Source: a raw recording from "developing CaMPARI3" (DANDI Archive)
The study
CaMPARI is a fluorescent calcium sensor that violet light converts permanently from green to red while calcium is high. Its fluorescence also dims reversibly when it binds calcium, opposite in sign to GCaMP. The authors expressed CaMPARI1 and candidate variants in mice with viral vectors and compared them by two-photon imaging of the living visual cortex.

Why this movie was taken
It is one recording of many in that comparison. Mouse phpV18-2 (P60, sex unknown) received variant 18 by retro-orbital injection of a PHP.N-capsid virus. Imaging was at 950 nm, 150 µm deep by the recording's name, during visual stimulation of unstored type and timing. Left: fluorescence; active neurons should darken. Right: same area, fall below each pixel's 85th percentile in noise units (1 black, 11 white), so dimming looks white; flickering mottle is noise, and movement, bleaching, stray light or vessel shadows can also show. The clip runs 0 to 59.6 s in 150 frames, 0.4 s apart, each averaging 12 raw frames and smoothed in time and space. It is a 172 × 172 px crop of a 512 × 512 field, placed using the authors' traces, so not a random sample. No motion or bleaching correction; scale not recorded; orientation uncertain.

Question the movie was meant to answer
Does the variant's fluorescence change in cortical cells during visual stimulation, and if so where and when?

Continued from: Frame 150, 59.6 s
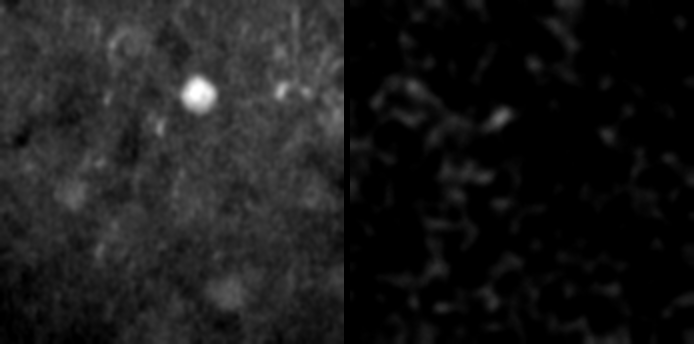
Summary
Spiking opens voltage-gated calcium channels. Calcium binding should dim variant 18, and brightness returns as pumps and exchangers clear the ion and the sensor releases it. These visual-cortex cells mostly stayed near their bright, presumably low-calcium state.

The strong event came in one faint soma. It began to fall at about 14.4 s, had lost about three quarters of its excess brightness over the neuropil by 15.6 s, regained half by 18.4 s and was fully back near 22.5 s. Sustained spiking followed by clearance and slow sensor unbinding explains this best. No soma repeated it. A hazy soma dimmed by about two fifths at 32.0–34.4 s, and part of another faint cell by about a fifth around 8 s and again near 13.6 s; both are close to noise. The brightest neuron's changes stayed within its ordinary fluctuation. Thin processes dipped too, near 23, 54 and 59 s.

The whole field also dimmed by about one percent every eight seconds, from about 5.6, 13.6, 21.6, 29.6, 37.6 and 45.6 s, but not clearly at 53.6 s. The tissue showed no measurable sideways shift or progressive loss of focus.

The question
The movie answers this partly. Fluorescence does change: one faint soma dims locally and reversibly from 14.4 to about 22 s, while the field, the brightest neuron and a process at its flank hold steady. This supports calcium reporting, although no independent calcium or spike signal confirms it. Whether vision drove that cell is not answered, because it fired once and stimulus timing is unknown. The eight-second rhythm suggests that the tissue follows a repeating stimulus; published CaMPARI recordings used 4 s gratings and 4 or 8 s of gray (PMC9871923). It need not be calcium, since gratings also lower GFP fluorescence in this layer through blood absorption (PMC12119086). One selected crop cannot show how often cells respond.

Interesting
1. The field dims every eight seconds, more where tissue is brighter and not in the central dark gap, so uniform stray light is unlikely. A different recording from this mouse dims at nearly the same phase, if both followed the same schedule from their start. Neuropil responds reliably to gratings (PMC5519560), but so do vessels. My confidence in the rhythm is good, in its cause low. Stimulus logs and a calcium-blind fluorophore would test it.

2. The responding soma holds a plateau, recovers by half, pauses, then finishes over four more seconds. Purified CaMPARI1 releases calcium at 0.29 per second (PMC6202339), slow enough to shape this decay, but the pause hints at late spikes. Patch recording during imaging, plus the variant's off-rate, would separate these.

3. The brightest neuron shows no clear event. A filled nucleus can mark reduced responsiveness with the related sensor GCaMP (PMC9699699), or the neuron may simply be silent. In a second recording from this mouse, an equally compact bright neuron dimmed by about a quarter for some ten seconds, so brightness alone does not abolish responses. My confidence is low; a nuclear stain and evoked responses across many cells would test this.

